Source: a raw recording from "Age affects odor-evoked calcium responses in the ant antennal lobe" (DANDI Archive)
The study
The authors image odour-evoked calcium signals in the antennal lobe of living clonal raider ants about two weeks or two months old, given five general odorants, two alarm pheromones or paraffin oil solvent, to ask whether odour coding differs with age.

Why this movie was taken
It is one of many recordings in that collection, not chosen for what it shows. A young adult worker (20 days old, clonal line B) received 48% isopropanol, a general odorant, triggered from 2.4 to 7.4 s. GCaMP6s in Orco-positive olfactory sensory neurons reports calcium in their axons in the glomeruli. Right antennal lobe, two-photon; up is lateral, right is anterior (the picture may be rotated or mirrored). Top row: mean of 4 planes 25-70 µm deep; bottom row: mean of 4 planes 85-130 µm deep. Left: fluorescence, contrast set separately for each row. Right: dF/F against the first 3 volumes (dark grey none, brighter a rise, black a fall). 40 volumes, 1.21 s apart, 0 to 47.18 s; 0.385 µm per pixel. Only 8 of 33 planes are used, so some glomeruli are missed. Planes are aligned in x and y only; depth shifts can cause flicker or bright and dark mottling, and bleaching is uncorrected.

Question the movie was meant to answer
Does calcium in the antennal lobe change around the isopropanol stimulus, and if so where, when and for how long?

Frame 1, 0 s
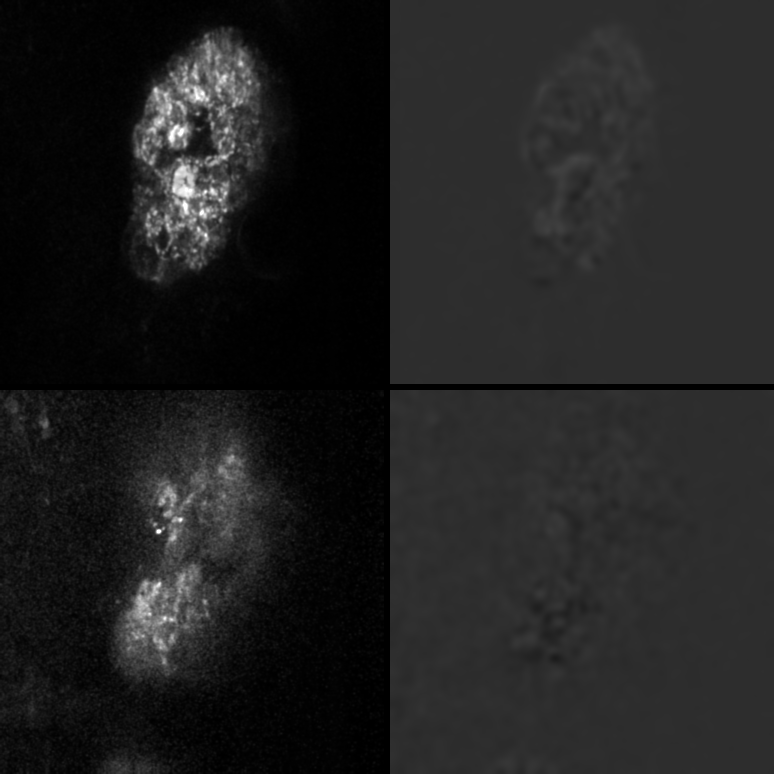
The antennal lobe is at rest here, about 2 s before the isopropanol trigger. It is the ant's first olfactory relay: sensory neurons in the antenna send axons into it, and in insects generally those expressing the same receptor converge on shared glomeruli, where they synapse with projection neurons and local interneurons. Clonal raider ants have about 500 glomeruli. Only the Orco-positive sensory axons carry GCaMP6s, so any signal is receptor-neuron input, not the lobe's output.

In the shallow slab, these axons fill an oval neuropil of tightly packed glomeruli, some brighter than others. Resting brightness mixes axon density, GCaMP level and baseline calcium, so it does not identify active glomeruli. The dark central gap lacks labelled terminals and is probably unlabelled neuropil or a tract. Deeper, labelled axons form a dense medial group and sparser lateral groups, with fine strands that are probably axon bundles; the haze there partly reflects light scattering.

Odour binding to Orco-containing receptors should depolarise particular neurons and let calcium into their terminals, so the test is which glomeruli brighten and for how long. For now dF/F is nearly flat, with only faint mottling at both depths. This volume belongs to the baseline, so that flatness is partly built in.

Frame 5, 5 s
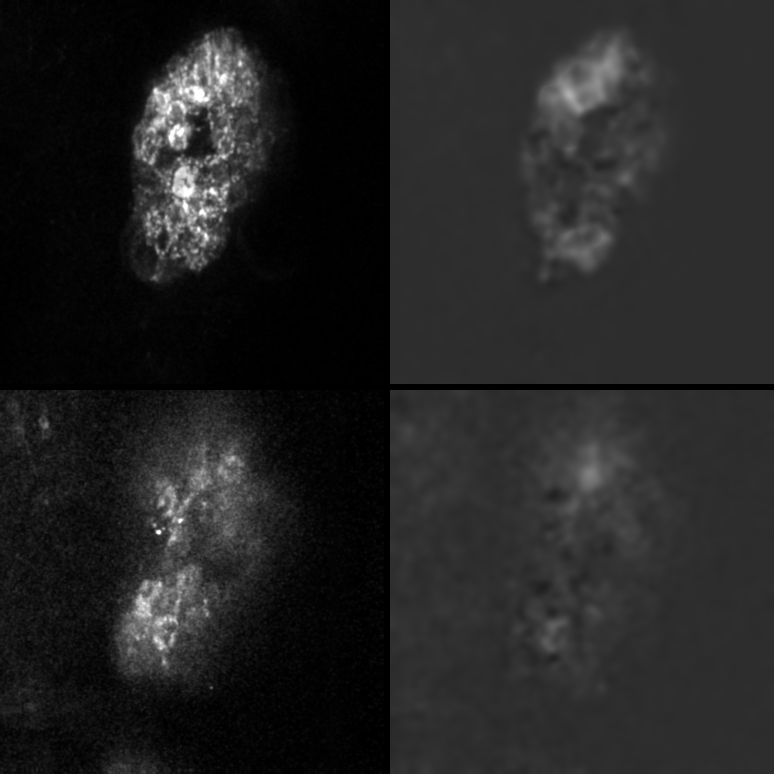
Isopropanol has probably reached the antenna, and a subset of Orco-positive sensory neurons is now loading their terminals with calcium. About 1.2 s after the trigger the lateral terminals show only a hint of a rise, about a tenth, at both depths, amid mixed bright and dark mottling; by 4.8 s GCaMP6s has risen clearly in a lateral cluster of the shallow slab, by 40% or more, and more weakly at its medial end and, faintly, along the anterior edge. The lag probably combines odour travel, receptor activation and GCaMP6s's slow rise, so it does not measure neuronal latency.

The input is selective: the brightest central glomerulus at rest barely changes and its bright neighbour gains only about a tenth, supporting the view that resting brightness does not mark activity. Several receptor types probably detect isopropanol at this concentration, though neighbouring active glomeruli merge here. Deeper, a diffuse lateral rise lies beneath the shallow cluster, so it may partly be out-of-focus light. The small medial patch there has dark neighbours, so a depth shift could explain it.

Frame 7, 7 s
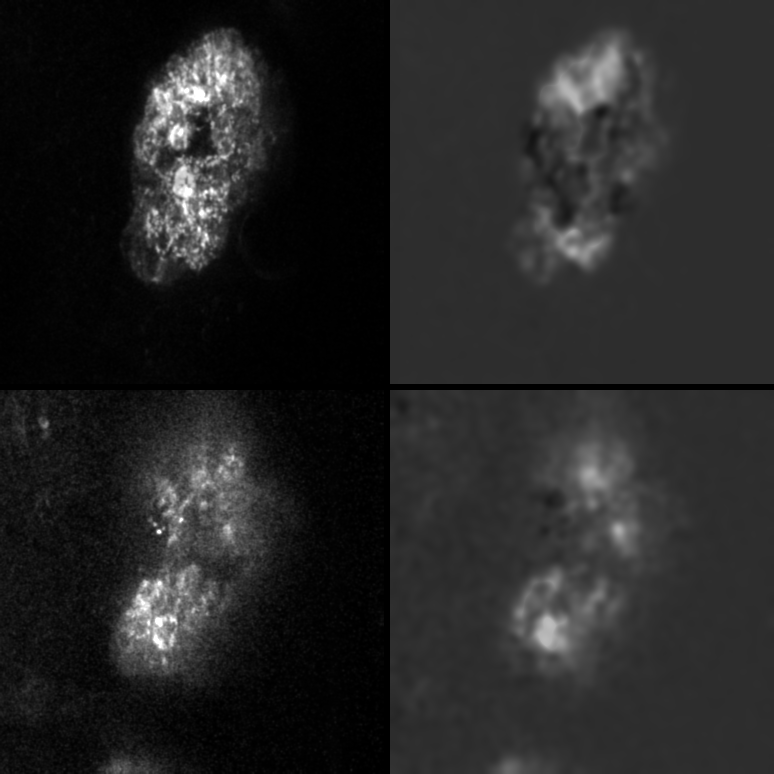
With isopropanol still being delivered, more sensory axon terminals are loading with calcium, and the response now clearly includes the deep lobe. One deep medial glomerulus rises steeply by 6 s and is brighter still at 7 s, while terminals around it and a separate spot along the anterior edge rise alongside. Persistence over two volumes makes calcium entry a likelier cause of the medial signal than the depth shift I suggested earlier. The shallow lateral cluster and medial end, already active, keep rising more modestly. The later deep medial rise may reflect receptors less sensitive to isopropanol, but volume timing and focus could also contribute.

A labelled structure medial to the lobe, possibly part of the opposite antennal lobe, brightens at 7 s. Odour reaching both antennae would do this, and the structure stays flat in this ant's propionic acid trial, where the imaged lobe shows no clear odour rise; calcium entry there is therefore likelier than movement.

Meanwhile, GCaMP6s fluorescence falls below baseline in patches of the shallow middle. In flies, GABA from local interneurons suppresses calcium in sensory terminals, and something similar is possible here. However, fine texture there also shifts, so slight tissue movement probably explains at least part of it.

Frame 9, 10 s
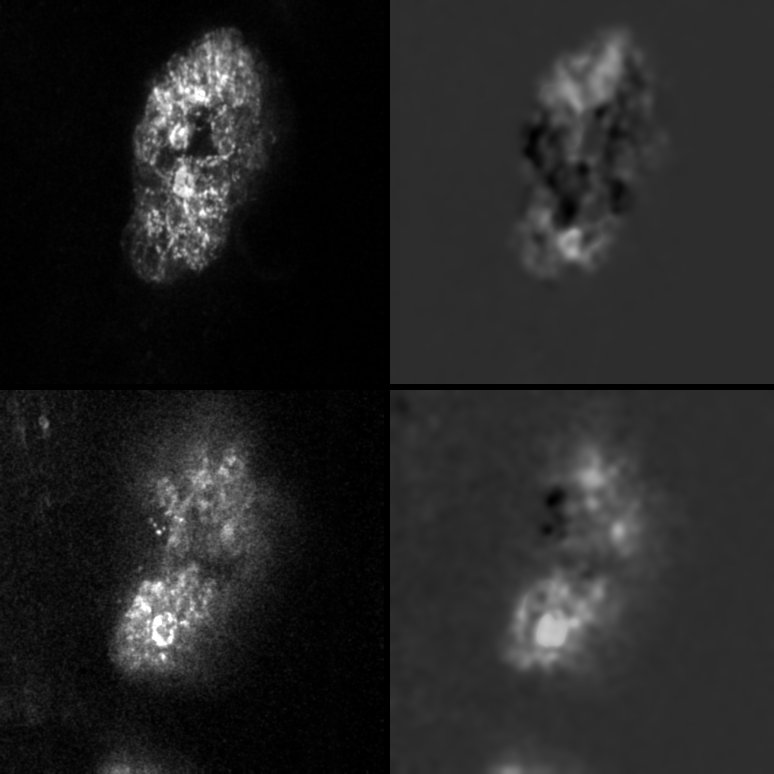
The deep medial glomerulus has about doubled its GCaMP6s signal and is levelling off about 2.3 s after the isopropanol trigger ended, while the shallow lateral input begins to fade. Its sensory terminals stand out as a bright ring around a darker core, matching other insects in which receptor axons often occupy a glomerulus's outer zone. The same ring was faintly outlined before the odour, so calcium has mainly brightened existing terminals, though a slight depth shift may sharpen it. Lingering odour, continued receptor firing, slow calcium clearance and slow GCaMP6s decay could all prolong the signal.

The shallow lateral cluster has dimmed since 8 s, and the medial end holds its level while narrowing to one strongest spot, so decay differs between glomeruli. The deep anterior spot is nearly steady. The structure medial to the lobe also stays bright, as expected if it too received odour input.

The fall in the shallow middle deepens step by step, and dark spots grow beside the deep lateral group. That fits sustained inhibition, but also slow tissue drift.

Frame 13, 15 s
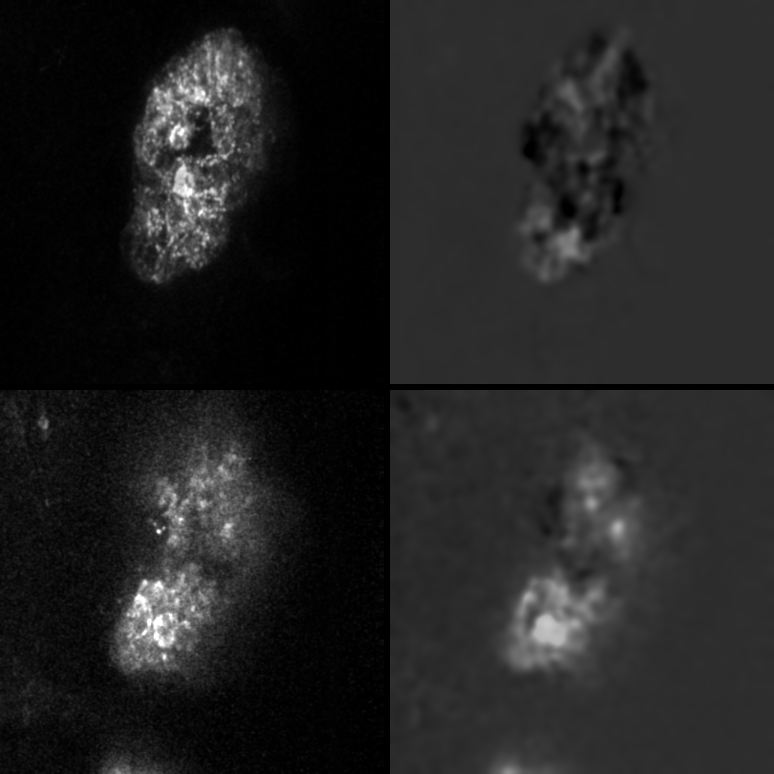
The two depths are now recovering at different rates. About 7 s after the isopropanol trigger ended, calcium in the shallow lateral terminals has fallen volume by volume to a few faint streaks, while the medial end keeps a weaker rise. The deep medial glomerulus has only begun to leave its plateau, still holding most of its peak rise, and the anterior spot persists, so those inputs outlast the stimulus by longer. Since all these terminals carry the same sensor, GCaMP6s decay alone probably cannot explain the difference. Their receptor neurons may keep firing on residual odour, or their terminals may have loaded more calcium and take longer to clear it. In flies, a 5 s odour can leave calcium raised in receptor terminals for tens of seconds, partly through release from internal stores [PMC3226658], so a similar slow component is possible here.

Shallow dips below baseline now reach the lateral and anterior edges. Inhibition or reduced firing after odour could contribute, but so could bleaching and drift. The dark spots beside the deep lateral group fluctuate and have weakened, which argues against steady inhibition there.

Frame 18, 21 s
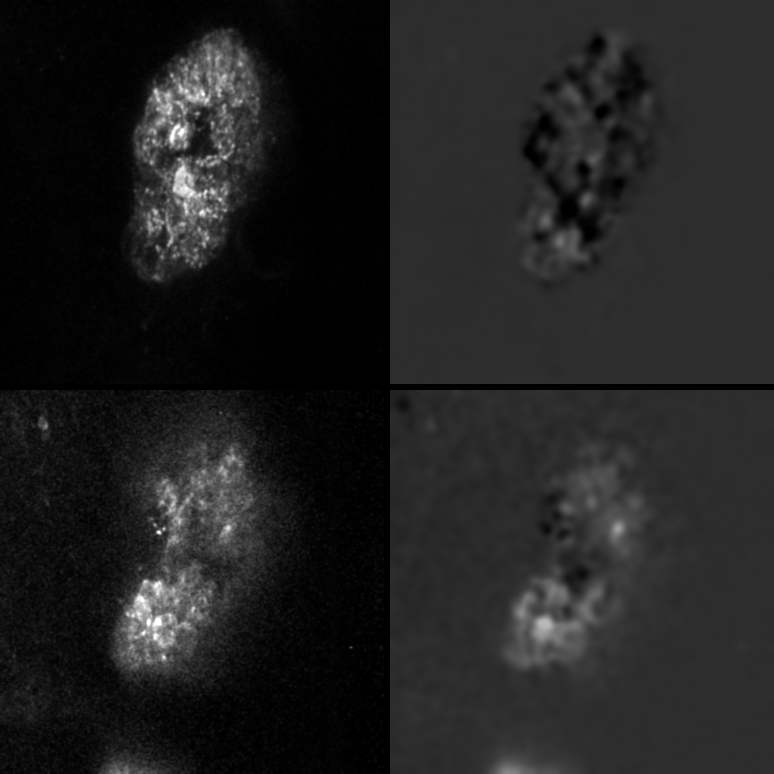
The deep medial glomerulus is now clearly recovering: its sensory terminals clear calcium faster than it enters, probably because receptor firing has waned. Its rise shrinks from about +90% at 15 s to about +55% by 21 s, about 13 s after the trigger ended. The ring in raw fluorescence dims and becomes uneven but keeps its outline, so falling calcium is likelier than a depth shift to be the main cause. Neighbouring medial terminals fade by a similar proportion, so the whole medial group recovers together, while the anterior spot dims only slightly. The shallow medial end keeps sinking toward baseline.

The deep lateral rise fades gradually too. It was still distinct at 15 s, when the shallow cluster above had nearly gone, so out-of-focus light is unlikely to explain all of it; some deep lateral terminals probably responded themselves.

The dark spots beside that group flicker without a steady trend. Their fine grain fits tissue drift at least as well as inhibition.

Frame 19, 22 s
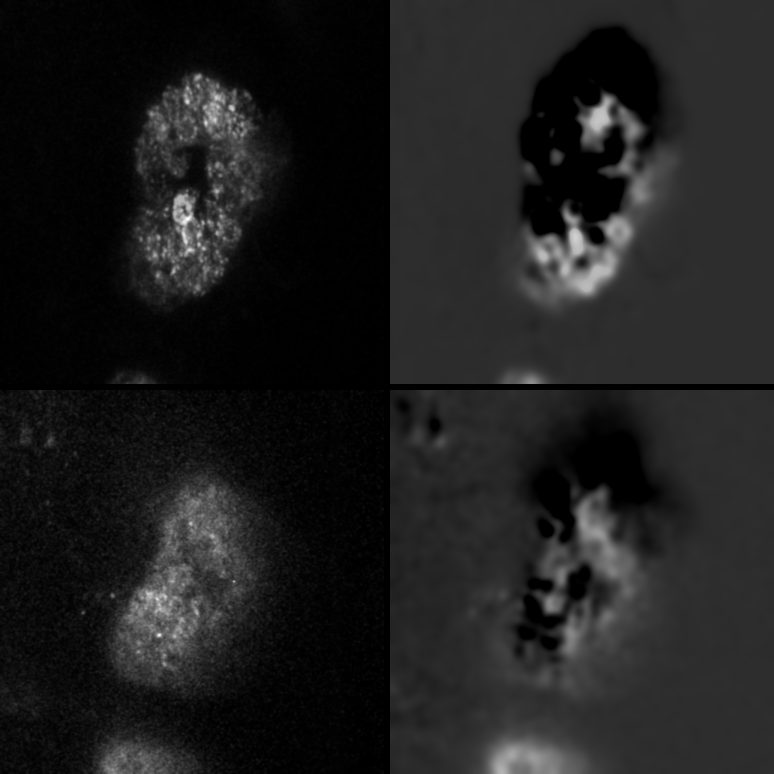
The brain itself has moved, probably through muscle contraction or a body movement by the ant, so this abrupt change is not a second odour response. Within one 1.2 s volume, about 14 s after the isopropanol trigger ended, the shallow lobe's lateral end retreats by about 16 µm, a bright central glomerulus shifts medially by about 12 µm and the medial border by about 5 µm, and different glomeruli come into view. The labelled structure medial to the lobe, possibly part of the opposite antennal lobe, grows in the deep slab and now enters the shallow one. With the deep lobe also blurrier, this suggests that both slabs now sample deeper tissue.

Large dF/F rises and falls therefore appear side by side because new terminals are compared with the baseline of others. The dark patches over the deep medial group do not show that its calcium collapsed, nor that inhibition began; its slow recovery simply cannot be followed in this volume. Such mobility strengthens the case that drift contributed to the earlier dark spots.

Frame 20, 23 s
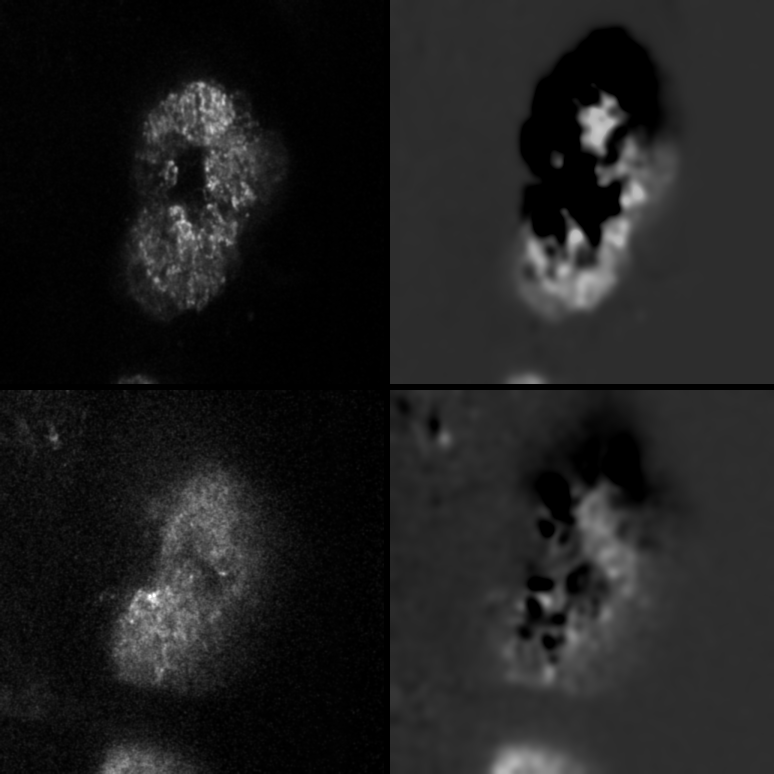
The brain has not sprung back from its abrupt movement and is still shifting, though less than in the previous step; whether the displacement will last cannot be judged from two volumes. The shallow lobe's lateral and medial borders both move slightly further medially. The bright central glomerulus breaks up into scattered terminals as the unlabelled gap widens, leaving distinct medial and lateral groups. That layout loosely recalls the deep lobe before the movement, but the individual terminals do not match it. The structure medial to the lobe stays in the shallow slab and is better evidence for deeper sampling, although a tilt of the brain could contribute.

The rises at the medial end and anterior edge spread and change shape, while the central and lateral falls persist. These follow the displaced anatomy, so they mostly compare different terminals with an outdated baseline. Some of the newly sampled terminals could still hold odour-evoked calcium, but this cannot be separated out.

In the deep slab, small bright terminals appear at the edge of the medial group, probably carried into focus. Dark patches there are smaller, which is not evidence of renewed calcium entry.

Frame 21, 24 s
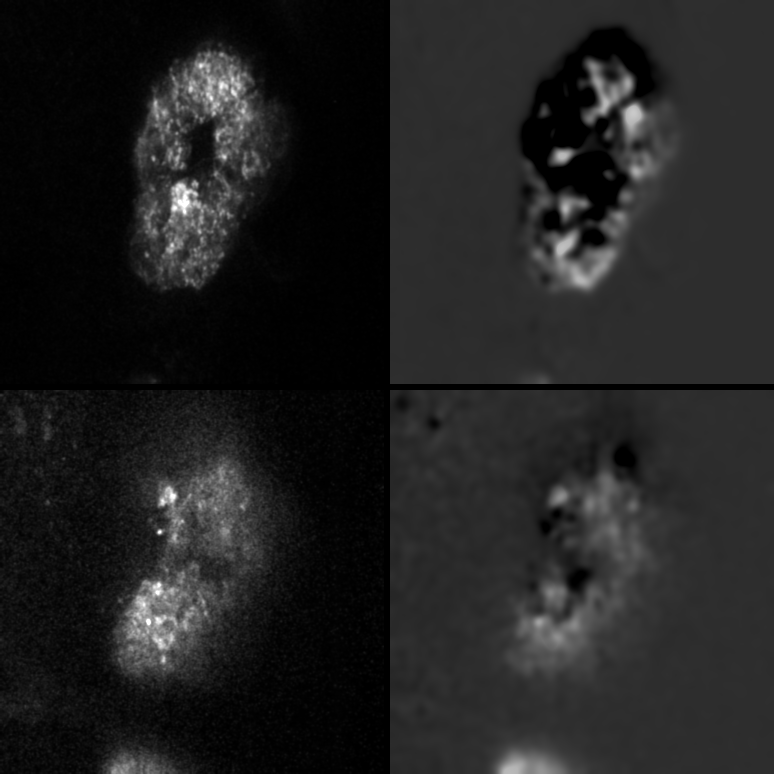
The brain is now moving back toward its resting position, as expected of a brief, partly reversed body or muscle movement. The shallow lobe's lateral and medial borders both shift laterally, its central gap narrows, and a compact bright glomerulus reappears just medial to that gap. The labelled structure medial to the lobe nearly leaves the shallow slab, as expected if depth is recovering too. It remains brighter in the deep slab than before the movement, however, so the return is incomplete.

Shallow dF/F still mixes strong rises and falls along the displaced anatomy, with no readable odour response. The deep slab has realigned sooner: its terminals look sharper, the ring of the deep medial glomerulus is back in view, and most dark patches shrink or vanish within one volume, too abruptly for relief of inhibition to be the likely cause. That glomerulus still carries a rise of about a third, below its 21 s level, so its terminals were probably still clearing calcium from the isopropanol response while the movement hid them, though imperfect realignment adds uncertainty.

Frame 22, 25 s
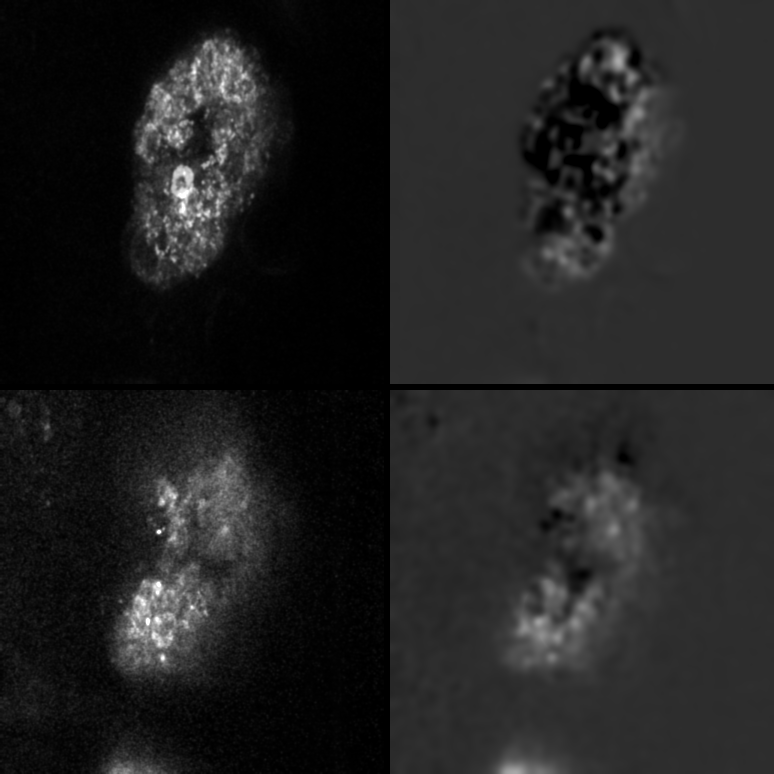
The brain is settling back further toward its resting depth, and no new odour response is evident. The shallow lobe's lateral tip reaches further laterally, its medial border follows, and the labelled structure medial to the lobe has now all but left the shallow slab. In the deep slab, where it was visible from the start, it is approaching its brightness before the movement. The compact glomerulus medial to the central gap resolves into a bright ring around a dark core. Its receptor axons probably fill the outer rim, but it sits amid dF/F falls, so its appearance reflects focus rather than fresh calcium entry.

The shallow lobe's broad rises and falls break into finer, weaker mottling as terminals near their baseline positions, supporting displacement as their main cause. Central falls remain, so realignment of this slab is incomplete.

In the deep slab, both medial and lateral groups show granular rises, with fewer dark patches. Its terminals match their arrangement before the movement closely enough to follow recovery again: the deep medial glomerulus holds a rise of about a third and the medial group about a fifth, continuing the decline seen up to 21 s. Residual depth error still makes these values approximate.

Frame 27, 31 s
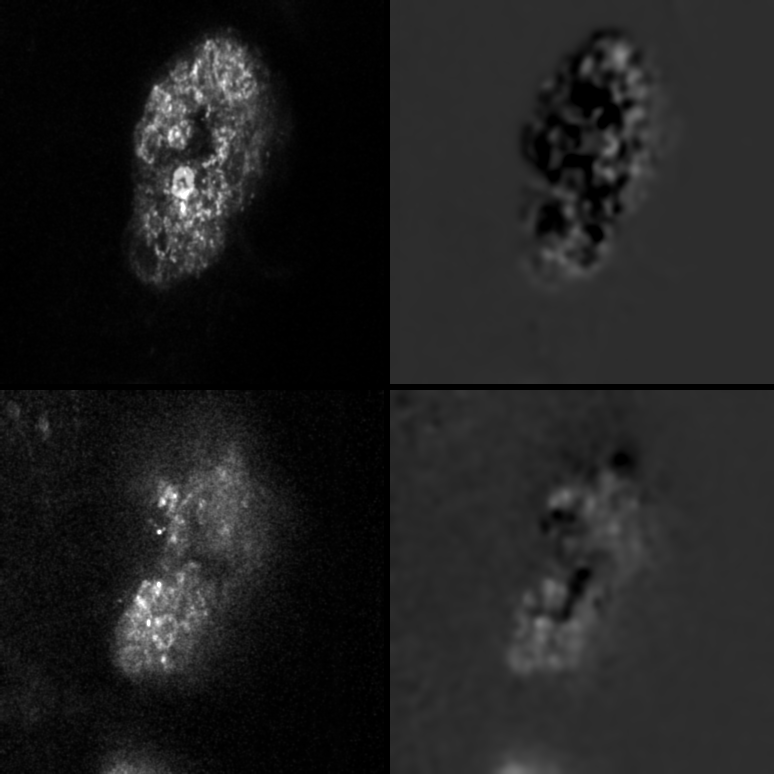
The brain has largely stopped moving, and the deep sensory terminals fade slowly with no sign of a second odour response. The ringed glomerulus and both lobe borders hold their places, so the ant's movement seems to have ended. Yet the central shallow falls persist and fine structure there still differs from the start, so the shallow tissue probably has not fully regained its baseline depth, whereas the deep slab is close to its arrangement before the movement.

Over about 6 s, the deep medial rise roughly halves, with small fluctuations, the anterior spot fades by a similar proportion, and the lateral group falls almost to baseline. Falling calcium in terminals that responded to isopropanol is the likeliest main cause, since the decline continues the one before the movement. The structure outside the lobe dims in parallel, as it would if its own odour response were ending, though residual settling and bleaching may contribute. A dark strip lengthens along the deep medial group beside a persistent rise; such neighbouring opposites fit slight displacement better than new inhibition.

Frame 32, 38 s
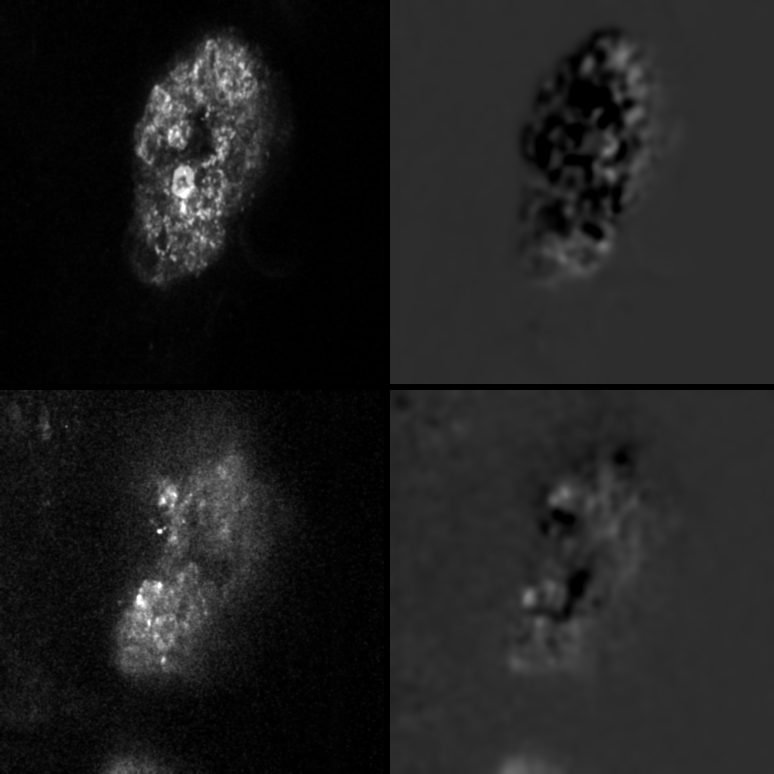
The deep sensory terminals continue their slow, uneven return toward baseline, about 30 s after the isopropanol trigger ended. The broad medial rise brightens briefly at 33 s, then thins to a weak, patchy remnant by 38 s, while the residue along the deep lateral and anterior side fades more gently. Calcium clearance probably contributes most, but bleaching and residual settling still cannot be excluded.

One small group of terminals at the posterior-lateral edge of the deep medial group departs from this trend: its signal jumps at 33 s to over 40%, stays up through 36 s and weakens slightly by 38 s. The same site rose with the odour, to over 50% at 13 s, and had sunk nearly to baseline after the movement. A second bout of receptor firing could reload these terminals. However, the jump begins in the same volume as the broad medial flicker, and the neighbouring bright terminals also change shape, so a slight focus shift is likelier. No such late rise appears in this ant's second isopropanol trial.

The shallow lobe keeps its ringed glomerulus, borders and central falls, with only the medial dark patch easing. These lasting offsets fit incomplete realignment better than ongoing inhibition.

